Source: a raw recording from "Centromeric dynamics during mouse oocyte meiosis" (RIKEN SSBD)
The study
Confocal time-lapses of mouse oocytes in meiosis, covering SUMO (a small protein attached to other proteins), PIAS SUMO ligases, Sgo2 and PP2A at centromeres, and centromeric cohesion.

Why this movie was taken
It is one of several recordings of tagged SUMO2 in its conjugatable (gg) form, identified from the folder name; the set also has SUMO3 gg, non-conjugatable SUMO3 (ga) and UBC9, the SUMO-conjugating enzyme. It is one of two recordings in its session, probably consecutive parts. Single merged panel: green is tagged SUMO2; magenta is not named for this set and is probably H2B-mCherry (chromosomes); overlap looks pale or white. Each frame is a maximum projection of 10 planes 2.7 µm apart, so depth is lost. 15 frames, about 9.41 min apart, 0 to 131.7 min from the first frame; the meiotic stage at the start is not recorded. Field 30 µm, 0.085 µm per pixel. Smoothed, gamma 0.8, one fixed contrast per channel; bleaching uncorrected. Whole-field jumps are probably re-centring. No treatment is stated. The recording was not selected for its content and may be uneventful.
Question the movie was meant to answer (inferred): where is tagged SUMO2 relative to the chromosomes in the oocyte, and does its distribution or level change over the recording?

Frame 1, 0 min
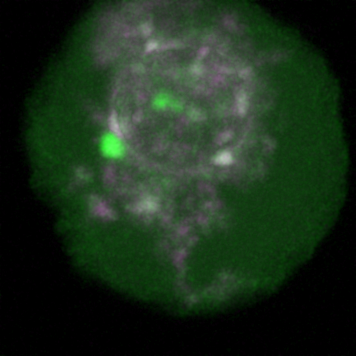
The subject is a mouse oocyte in meiosis I. A fully grown oocyte waits in prophase with its paired chromosomes inside a very large nucleus, the germinal vesicle; on resumption, the envelope breaks down, the chromosomes condense and a spindle forms. SUMO2 carries its conjugatable di-glycine end, so UBC9 and ligases such as PIAS can attach it to nuclear and centromeric proteins. The movie asks where that pool sits relative to chromatin, and whether it shifts.

The oocyte appears to be still at the germinal vesicle stage. SUMO2 fills a sharply bounded disc about 27 µm across, the right size for the germinal vesicle rather than the whole egg, and the surrounding cytoplasm is nearly dark, so the nuclear envelope is probably intact. Chromatin (probably H2B) forms a rim about 12 µm wide around what is probably the nucleolus, with strands trailing outward, resembling a surrounded-nucleolus configuration. Compact pale spots on the rim, rich in both signals, may be pericentromeric heterochromatin carrying SUMO2, a site where SUMO also gathers in other mouse oocytes (PMC9194678), though thicker chromatin could also contribute. SUMO2 is most concentrated in a 2 µm body against the rim and a smaller irregular one projected over the nucleolus; both show little extra chromatin signal, suggesting nuclear bodies rather than centromeres. True PML bodies are unlikely, since mouse oocytes lack them, whereas SUMO-rich dots occur in the nucleolus of growing oocytes (PMC9194678); a speckle-like body is another guess.

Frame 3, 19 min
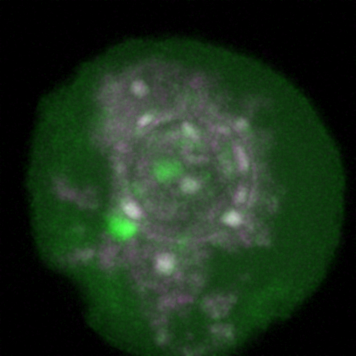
The germinal vesicle is still closed and holding its SUMO2 pool: nucleoplasmic signal stays about as strong and ends sharply at a dark cytoplasm. The envelope is not rigid, though. A shallow indentation on the side near the large SUMO2 body deepens over the 19 min, probably from cytoplasmic forces on a flexible envelope. Envelope wrinkling can also precede breakdown in mouse oocytes, but with no leakage this alone does not show that meiosis has resumed.

Chromatin keeps its rim around the probable nucleolus while the outlying strands rearrange. Several spots rich in both SUMO2 and chromatin look rounder and more distinct by 19 min, which could be early compaction of pericentromeric heterochromatin or a change in their depth or orientation. The large SUMO2 body stays beside one such spot throughout, suggesting a stable association. The smaller body over the nucleolus brightens, then dims, so it shows no clear trend in SUMO2 content.

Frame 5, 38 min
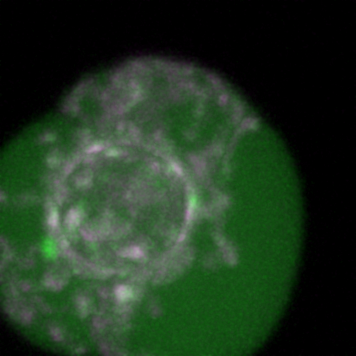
The germinal vesicle remains closed, but its contents reorganise between 28 and 38 min. Nucleoplasmic SUMO2 still ends at a sharp boundary with no leakage into the cytoplasm, yet it rises by about 45%, after staying level for the first 28 min. Over the same interval the large SUMO2 body shrinks from about 2.1 to 1 µm and keeps only about a seventh of its excess signal, and the body over the nucleolus is gone. These bodies are probably dispersing, though they are far too small to supply the whole rise; release from chromatin, import from the cytoplasm or clearer imaging could contribute. A small SUMO2-rich spot now sits on the opposite rim, but its identity is uncertain.

The chromatin changes too. The rim becomes a crisper, continuous ring around the probable nucleolus, and strands reach the envelope at a chromatin-lined bulge edged by a notch. The large body and a bright chromatin spot beside the ring keep roughly their places around the nucleolus, so rotation of the whole nucleus explains little; real movement of strands toward the envelope is more likely, with depth a smaller contribution. In sibling oocytes of this set, nuclear bodies likewise fade and strands line the envelope just before breakdown, so this may be an early step of meiotic resumption.

The earlier indentation has smoothed out by 28 min as far as its edge can be seen, which suits a flexible envelope. The pale spots are no longer more distinct, so the suggestion of early compaction is weakened.

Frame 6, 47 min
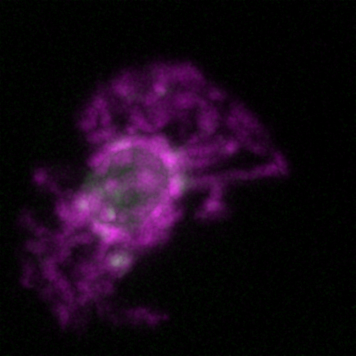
The germinal vesicle has broken down: between 38 and 47 min the oocyte loses its nucleoplasmic SUMO2 and the sharp nuclear edge, so meiosis has resumed. Bleaching or lost focus would not remove SUMO2 this abruptly while chromatin stays bright. The pool probably spilled into cytoplasm over twenty times larger in volume (assuming an oocyte about 75–80 µm across), where dilution could make it nearly invisible without degradation. The dispersing bodies and rearranging strands at 38 min were therefore probably early steps of this breakdown, and the notch may have been too.

The nucleolus is the exception. SUMO2 fills the inside of the chromatin ring as an even, sharp-edged disc about 8 µm across, clearly above the dark cytoplasm, so the nucleolar mass still holds SUMO2, or SUMO2-modified proteins, after the nucleoplasm has emptied. The ring itself shrinks from about 12 to 8–9 µm and its wall thickens unevenly, suggesting a shrinking nucleolus with chromatin condensing inward. Outlying strands still trace part of the former envelope, so gathering is incomplete.

The large SUMO2 body is no longer recognisable, probably dispersed. SUMO2 is also brighter in several compact spots around the ring and one just outside it, plausibly pericentromeric; retained conjugates are likely, but no centromere marker confirms the site.

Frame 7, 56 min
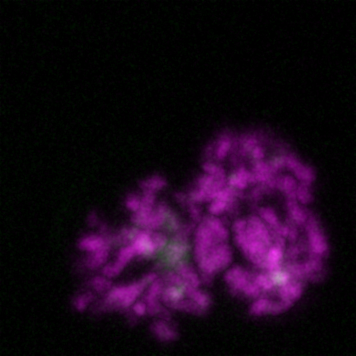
The oocyte is converting its chromatin into separate condensed chromosomes, early after germinal vesicle breakdown. Within 9 min the perinucleolar ring has opened and vanished, so the nucleolar scaffold has probably disassembled. Long thin strands have given way to thick, short blocks, including two smooth ovals about 3 by 5 µm, plausibly individual bivalents or closely overlapping ones. CDK1 and condensin are the likely drivers, though neither is labelled.

The chromosomes draw together only slightly, from about 24 to 23 µm along their longest span, and remain in two loose lobes with no spindle-like alignment. The shift of the whole group may be re-centring, and rotation could account for some of the new arrangement.

SUMO2 does not return to the nuclear region at large. It persists in a few compact spots on chromosomes, supporting selective retention, plausibly at pericentromeric chromatin; the two ovals carry little. The 8 µm SUMO2 disc inside the ring is gone, and a diffuse patch about 2.5–3 µm wide now lies between the lobes, partly overlapped by chromatin. It is probably what remains of the nucleolar interior, although the collapse itself fell between frames.

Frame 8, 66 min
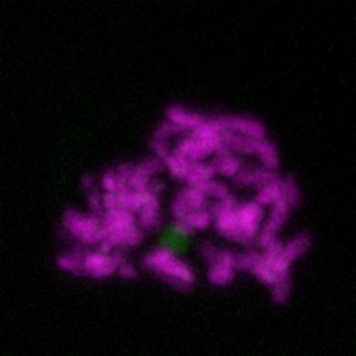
The chromosomes are still condensing and resolving from one another, but the oocyte shows no sign yet of lining them up on a spindle. Blocky chromatin is separated by clearer gaps, and a branched, thick-armed figure at the edge of one lobe could be a bivalent or two overlapping chromosomes. The smooth ovals are no longer distinct, so they may have been overlapping chromatin rather than single bivalents. The group's longest span falls from about 23 to 21 µm, so gathering continues slowly.

SUMO2 has nearly disappeared from the chromosomes: the compact spots of 56 min have faded to at most faint traces, and the mean signal over chromatin drops by nearly half. That weakens my reading of stable retention there. SUMO proteases may have removed conjugates, though depth changes or bleaching could contribute.

The central SUMO2 patch persists as a discrete body about 2–2.5 µm wide, now almost free of overlapping chromatin. It is therefore probably a non-chromosomal assembly, most simply the condensing nucleolar remnant, rather than a centromere.

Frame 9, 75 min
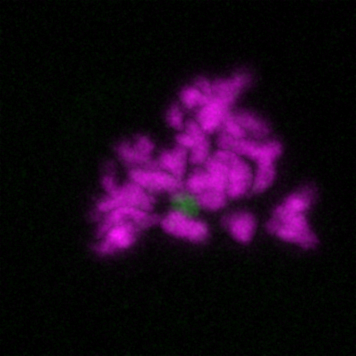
The oocyte is still compacting its chromosomes and resolving them from one another, and the group has drawn in slightly, from about 21 to 19 µm across. The gap between the two lobes is now largely filled by chromatin, though rotation could contribute. The branched figure at the edge has become a shorter, thicker block of about 4 by 5 µm, separated from its neighbours, and a smaller block beside it has rounded up. Both are plausibly bivalents shortening as condensin acts. No plate or common axis has formed, so any spindle present has not yet aligned the chromosomes.

SUMO2 still marks the central body, which moves with the surrounding chromosomes and stays beside the same rod-shaped one, so it is probably held among them rather than drifting freely. The body narrows from about 2.2 to 1.9 µm while its peak brightens, which suggests its material is compacting and argues against bleaching as the main cause of the earlier loss from chromosomes. Chromosomal SUMO2 remains at faint traces, with no clear centromeric pattern.

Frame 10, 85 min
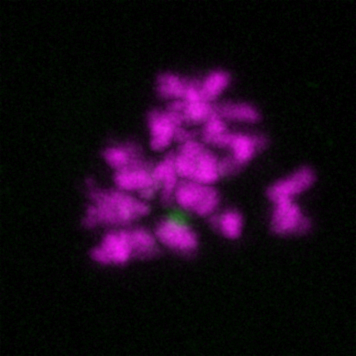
The oocyte is resolving its chromatin further into individual chromosomes, probably bivalents, as continued condensin-driven compaction would predict. Dark gaps now separate many thick blocks that were merged at 75 min, and some show arms meeting at an angle. The detached chromosome at the edge now appears as two thick arms joined at a kink, about 5–6 µm end to end. This suits a bivalent bent near a chiasma, although two touching chromosomes could look alike. Its reopened outline means the shortening I described at 75 min may have been partly a change of orientation.

The group still spans about 19–20 µm, so gathering has paused, with no plate or common axis. Microtubules may already be pushing chromosomes apart, but none are labelled.

SUMO2 remains in its body beside the same chromosome, supporting a lasting association. The visible body is smaller, about 1.5–2 µm, and slightly dimmer; it could be shrinking, or partly hidden by the chromosome it now overlaps. No centromeric SUMO2 pattern has emerged.

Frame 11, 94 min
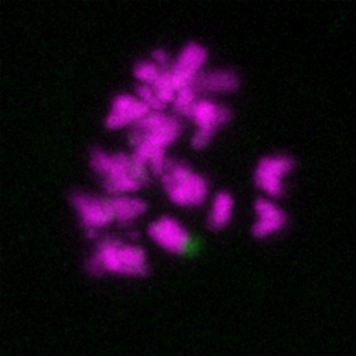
The oocyte is spreading and individualising its chromosomes rather than aligning them. The group lengthens from about 16–17 to 20 µm along one direction while its width stays near 19–20 µm, and dark space opens between several neighbours. In other mouse oocytes an apolar microtubule mass individualises the chromosomes within about an hour of breakdown (PMC4501430); it is probably acting here too, but rotation of the group could contribute and no spindle is labelled.

The kinked figure at the edge has become two V-shaped blocks, each about 3 µm, separated by a narrow gap. Homolog separation is unlikely this early after breakdown, so these are probably two neighbouring bivalents, which weakens my 85 min reading of one bent bivalent. A thin, unresolved link remains possible.

SUMO2 stays in its body, now at a different end of what appears to be the same chromosome, so either the chromosome turned or the body slid around it. Although more exposed than at 85 min, the body is only about 1.6 µm wide and gives less total signal, so it is genuinely shrinking rather than merely hidden. Chromosomes show only faint SUMO2 patches, with no consistent centromeric pattern.

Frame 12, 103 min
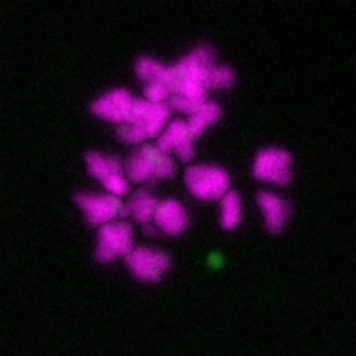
The SUMO2 body has come away from the chromosome it had accompanied, so its attachment was not permanent. The body was touching the chromosome's end at 94 min and now lies about 3 µm clear of the oval that best matches it, with the two having shifted in different directions. My reading of a lasting association was too strong: the link was probably weak, or the body was merely confined among the chromosomes. Microtubule-driven movement could have parted them, although projection may have exaggerated the earlier contact. The freed body is rounder and only about 1.3 µm wide; its peak is no dimmer but its total signal is lower, which suits a droplet-like assembly that compacts while slowly losing material, or partly better focus.

The oocyte's chromosomes are becoming more compact, separate blocks, as continued condensation predicts, while the group still spans about 19–20 µm and forms no plate. The two edge blocks change shape independently across a persistent gap, supporting two bivalents. SUMO2 on chromosomes remains limited to faint patches, one slightly clearer between two overlapping blocks, so a consistent centromeric pattern is still lacking.

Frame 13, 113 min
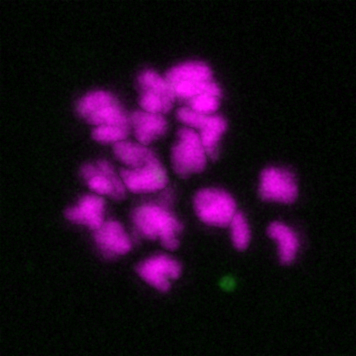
The oocyte continues to individualise its chromosomes without aligning them. The two edge blocks part, their gap widening from under 1 to about 1.6 µm with no visible link. That further supports two neighbouring bivalents, since homolog separation is not expected about 70 min after breakdown. The lower one now shows a curved shape, while the star-like cluster at the opposite end resolves into rounder blocks, consistent with arms shortening, though turning could contribute. The group's longest span grows from about 20.5 to 22.5 µm with little change across it, so early microtubules may be spreading it, but no plate forms.

The SUMO2 body shifts about 2 µm, and the chromosomes along the same flank, including the edge blocks, shift 2–3 µm in the same direction, so shared flow or a common push probably carries them together. The chromosome that the body had touched does not follow: the best match stays back among the inner blocks and the gap widens from about 3 to over 4 µm, which argues against a tether between them. The body stays about 1.3 µm wide and is dimmer, which one interval cannot distinguish from focus or bleaching. One faint SUMO2 patch apparently stays with the central overlapping chromosomes; a general centromeric pattern is still absent.

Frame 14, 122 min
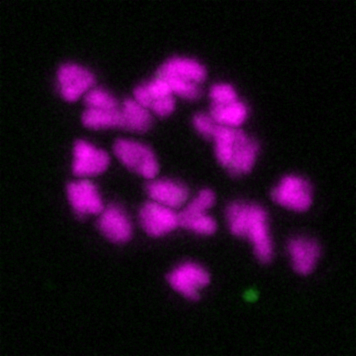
The oocyte's chromosomes are moving outward and leaving a chromatin-poor interior, the clearest sign yet of an organised force. The spread is uneven: the group's longest span grows from about 22.5 to 27 µm while the extent across it stays near 17–18 µm. Chromosomes at opposite ends shift in opposite directions, so re-centring cannot explain it, and a dark space about 4–5 µm wide opens between the upper arc and the central blocks. In other mouse oocytes an apolar microtubule mass separates the chromosomes before they gather into a belt about 2 h after breakdown (PMC4501430); such a mass is probably acting here, about 80 min after breakdown, and may already be growing unequally, though no microtubules are labelled and tilt could contribute.

Roughly 18–20 blocks can now be distinguished, close to the 20 bivalents a mouse oocyte carries. This fits the edge blocks being two bivalents, not separated homologs.

The SUMO2 body again moves about 2 µm in step with the chromosomes on its flank, keeping about 3 µm from the nearest ones without touching any, so shared flow remains the simplest reading. Its total signal holds while its width falls to about 1.1 µm, so the material is still compacting. Chromosomes show only a faint central SUMO2 patch, with no centromeric pattern.

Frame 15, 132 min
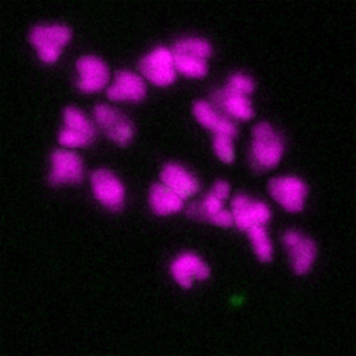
The oocyte's chromosomes keep moving outward, strengthening the case for a growing microtubule mass, although none is labelled. The expansion is clearly directional: the group's longest span reaches about 31 µm while the extent across it stays near 18 µm, so an evenly swelling ball alone does not describe it; an elongating mass, tilt or one far-flung chromosome could contribute. The outermost upper chromosome shifts about 4 µm while those on the opposite flank barely move. An elongated interior chromosome parts from the central pair by about 4 µm, enlarging the hollow. About 19–20 compact bodies are now distinguishable, close to the expected 20 bivalents. No plate forms, so the movie ends in prometaphase I, before alignment.

The SUMO2 body moves about 1.2 µm while the chromosomes near it stay nearly still, so its gap to one narrows and to another widens; it behaves as a separate particle rather than a tethered one. The body is now about 1 µm wide and clearly dimmer. Having halved in width since 66 min, it is probably dissolving or losing SUMO2, though defocus could deepen this last drop. Faint SUMO2 patches on the elongated chromosome, the central pair and one other may be pericentromeric. Overall, the major redistribution was nuclear loss at envelope breakdown, with little chromosomal SUMO2 detectable afterward.

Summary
A fully grown mouse oocyte stores SUMO2 with its chromatin inside the germinal vesicle, then releases much of that pool when meiosis resumes. From 0 to 28 min, SUMO2 filled the closed nucleus at a steady level, with brighter pools in two bodies and in spots on chromatin around the probable nucleolus. By 38 min the bodies were dispersing, nucleoplasmic SUMO2 had risen by about 45% and chromatin strands reached the envelope. Between 38 and 47 min the germinal vesicle broke down. Nucleoplasmic SUMO2 almost vanished, probably by dilution into the cytoplasm, while the perinucleolar ring briefly survived with an 8 µm SUMO2-filled interior. By 56 min the ring was gone and chromatin was condensing into blocks, probably through CDK1 and condensin. Chromosomal SUMO2 spots faded by 66 min, but one chromatin-poor SUMO2 body, probably the nucleolar remnant, persisted and shrank from about 2.2 to 1 µm. The chromosomes individualised from 75 to 113 min, then spread outward from 122 to 132 min, mainly along one direction, probably pushed by unlabelled microtubules. About 19–20 compact bodies were distinguishable at the end, close to the expected 20 bivalents. The movie ends in prometaphase I, without alignment or anaphase.

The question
The movie answers partly. SUMO2 clearly changes distribution: it is nucleoplasmic, in nuclear bodies and enriched at some chromatin before breakdown (0–38 min), largely lost from the nuclear region at 47 min except for the nucleolus and a few chromatin spots, and after 66 min confined mainly to one body. That body sits among the chromosomes at 75 min, lies outside them by 103 min and is small and dim at 132 min. Chromosomes keep only a faint, slowly falling signal with occasional patches after 66 min. A centromeric pool is not established: no centromere marker is present, depth is lost, and weak conjugates could fall below detection at this fixed contrast. Total SUMO2 level is also unresolved, because dilution, bleaching and focus cannot be separated from degradation or deconjugation.

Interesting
1. A SUMO2 body outlasts the nuclear envelope by about 85 min, shrinks steadily and leaves the chromosome group. Similar bodies appear and shrink in three sibling oocytes carrying SUMO2 or SUMO3, but none is visible after breakdown in one UBC9 oocyte, so it is a regular feature rather than an oddity of this cell. Descent from the nucleolus is likely, because SUMO2 fills the nucleolar interior at 47 min, but the step to the 56 min body was not caught, and overexpression could enlarge it. PML bodies are a poor candidate, as mouse oocytes lack them (PMC9194678). Nucleolar co-labelling, faster imaging, dose reduction and a SUMO2-ga control from the germinal vesicle stage would help.

2. Before breakdown the large nuclear SUMO2 body loses most of its signal while the nucleoplasm brightens, and compact chromosomal spots that survive to 56 min fade by 66 min. Staged dispersal and deconjugation is possible, as siblings also lose their nuclear bodies around breakdown; confidence is low to moderate. SENP inhibition, a centromere marker and three-dimensional quantification would test it.

3. Chromosomes disperse outward about 80–90 min after breakdown, opening a hollow and stretching the group to about 31 by 18 µm. The motion is fairly secure, since opposite ends move apart; a microtubule mass as its cause fits other mouse oocytes (PMC4501430) but is unseen here. Labelled tubulin and acute nocodazole would test it, and UBC9 inhibition would show whether SUMOylation matters.

